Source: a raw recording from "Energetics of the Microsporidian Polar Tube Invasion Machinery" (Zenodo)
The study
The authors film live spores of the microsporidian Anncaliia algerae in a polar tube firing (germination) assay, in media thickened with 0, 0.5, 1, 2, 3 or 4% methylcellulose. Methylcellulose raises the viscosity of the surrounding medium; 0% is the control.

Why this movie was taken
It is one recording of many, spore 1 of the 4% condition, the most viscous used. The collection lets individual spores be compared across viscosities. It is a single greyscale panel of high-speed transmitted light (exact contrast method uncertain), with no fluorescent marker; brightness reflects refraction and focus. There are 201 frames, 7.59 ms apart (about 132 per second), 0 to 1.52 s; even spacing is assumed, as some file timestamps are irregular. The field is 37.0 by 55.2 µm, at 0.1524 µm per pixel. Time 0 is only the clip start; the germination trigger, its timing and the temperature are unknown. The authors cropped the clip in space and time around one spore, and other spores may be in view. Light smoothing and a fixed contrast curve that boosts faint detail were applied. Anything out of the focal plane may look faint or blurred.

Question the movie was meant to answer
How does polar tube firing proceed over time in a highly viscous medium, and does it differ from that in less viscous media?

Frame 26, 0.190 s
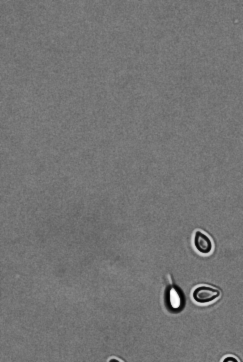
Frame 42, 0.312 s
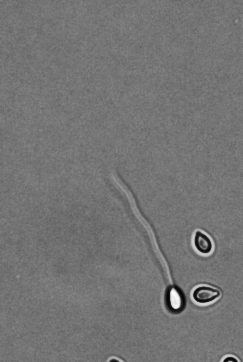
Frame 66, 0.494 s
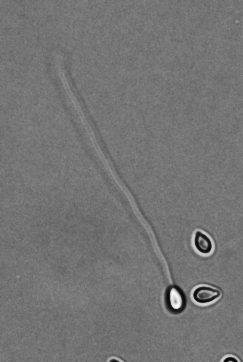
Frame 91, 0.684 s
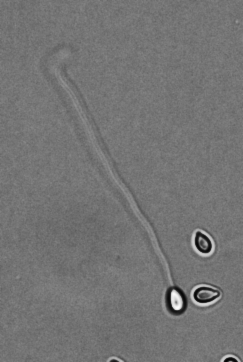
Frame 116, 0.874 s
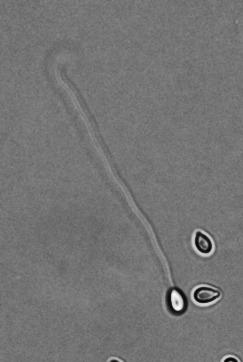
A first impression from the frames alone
The tube stops abruptly, holds, then restarts slowly, while the spore springs forward and slides back. Seen: the tube end advances at roughly 200 µm/s up to about 0.39 s, then lies almost in the same place at 0.388 and 0.433 s. A blurred end then appears beyond it by 0.471 s and creeps a few micrometres further until about 0.56 s. The notes record the spore springing forward about 0.1 µm at 0.34-0.43 s, overlapping the hold, and sliding back by 0.494 s, as the end advances again. Inference: this may be a two-stage end to eversion, in which driving force drops, or the tip jams or meets a surface, and slower eversion then resumes and reloads the anchor. The matching spore motion argues against a purely optical pause. A steep turn out of focus followed by a return toward focus remains possible. The background does not describe a stop and restart.

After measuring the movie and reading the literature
The tube's pause comes from misordered frames
In this one movie, the apparent stop and restart of the firing tube is very probably caused by six frames stored out of order; put back in order, the tube slows sharply without stopping, while the spore body shifts by a little over a tenth of a micrometre.

The microsporidian spore fires a tube that turns inside out as it grows. The first reader saw the tube end halt in 4% methylcellulose, then creep on, while the spore sprang forward and slid back, and proposed a two-stage end to eversion. Two tests it needs, multi-plane imaging and the raw file's own frame order, could not be run.

The halt does not survive frame-by-frame tracking. In stored order the tip twice jumps back about 1.5 µm within 7.6 ms. One block of six frames, 54-59, is scrambled. The spore image puts them in the order 56, 58, 59, 54, 55, 57 in six of six variants. The tip ranks that order first to third of 720 in eight of nine variants, though two pairs of frames are near-ties. Neighbour drift, an independent check, ranks it third and the stored order 471st. Image similarity of the neighbours is uninformative. None of five other movies shows such a block in its tube, and planted scrambles there were exactly recovered in 22 of 26 windows. Timestamps in this clip are irregular, but so are those of an unscrambled movie, so the origin is unknown.

Re-sorted, the tip slows from about 250 µm/s to 80, then 36-49, without going backward. A one-frame pause remains possible. After frame 60 the end leaves focus and projection may exaggerate the slowing. A slow tail is also clear in one other 4% movie and one 0% movie. The source paper fits sigmoids to length at all viscosities, and the earlier study reports similar peak speed followed by a static phase. Published pauses concern nuclei inside the tube.

The spore does move. Against neighbours it goes back 148 nm, forward 118 nm as the tip slows, then back again to -688 nm by frame 197. In 4% spore 4 it also goes back and then forward, about 190-200 nm each way. That is two of two usable spores. A simple load-and-release account is not well supported, however: in spore 4 about 62 of 203 nm of forward motion came while the tip was still accelerating, the backward shift came when the tip was slowest, and front and rear edges moved by different amounts, so shape or brightness change contributes. The slide-back occurs in one of two. Force was not measured.

The two-stage eversion reading is therefore not supported: its key evidence is a frame-order artefact in this one file. Speeds computed from stored order at 0.40-0.45 s would be wrong. No other movie needs correcting on this evidence.

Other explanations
1. True stop, jam or surface contact, then restart: about 2%. For: stored frames 52 and 58 look alike, and one re-sorted step is flat. Against: stored frames 54-55 already lie about 1.5 µm further, and re-sorted speed is 36-49 µm/s.
2. Real oscillation in stored order: about 2%. Against: tip, spore and neighbour drift all favour re-sorting.
3. Projection and focus: the end blurs and turns out of plane after about frame 60, so the slow tail may be partly foreshortened (about 50%). Defocus alone would not reorder spore and neighbour positions. Multi-plane imaging is needed and unavailable.
4. Spore shift is partly a change in brightness or shape: about 50% that it contributes. In spore 4 the front edge moved back only about 85 nm against 190-250 nm for the rear measures. All edges do move forward in both spores, so it is unlikely to be the whole (about 10%).
5. Stage drift: rejected for the fast main-movie motion (neighbours move under 10 nm in frames 47-56). In spore 4, neighbours drift about 70-100 nm over frames 41-77, so part of its forward motion is drift correction.

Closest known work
Nearest, opened: PMC10942582, same dataset; sigmoid length curves, peak velocity unaffected by viscosity. Left as new: only the misordering of six frames in this file, a data-quality note. PMC7526891 (opened, passages): A. algerae peak 235 ± 61 µm/s, elongation, then a static phase of 790 ± 360 ms, then cargo; speed agrees, pauses there are of nuclei. PMC10931468 (opened, passages): Vairimorpha kinetics congruent with earlier work; no spore motion in passages read. PMC10381864 (opened, passages): review of the three phases. PMC10865828 and PMC10468886: search results only.

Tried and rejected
No identical frame pairs; the 56-57 step has the largest frame difference. First tracker failed and was replaced. Whole-field order scan was insensitive; replaced by crop scans with planted scrambles. Limits of that control: planted scrambles were missed in 4 of 26 windows in other movies, and 0 of 4 were recovered in the main tip crop after frame 62, where the tip barely moves. Spore crops gave gains up to 9.6% (4% spore 4) and 7.8% (0% spore 7) without a visible scramble, so small rearrangements there are not excluded. 0% spore 7: kymograph striping at 57-65 is sideways waving of a lengthening tube; its spore track is contaminated by the tube and not used. 4% spore 8's firing spore is cut by the crop; spore 6 drifts and refocuses; 0.5% spore 5's spore was not tracked. An earlier draft said control windows gained 0-1.1; the correct range is 0-1.4. Literature search on misordered camera frames found nothing relevant.

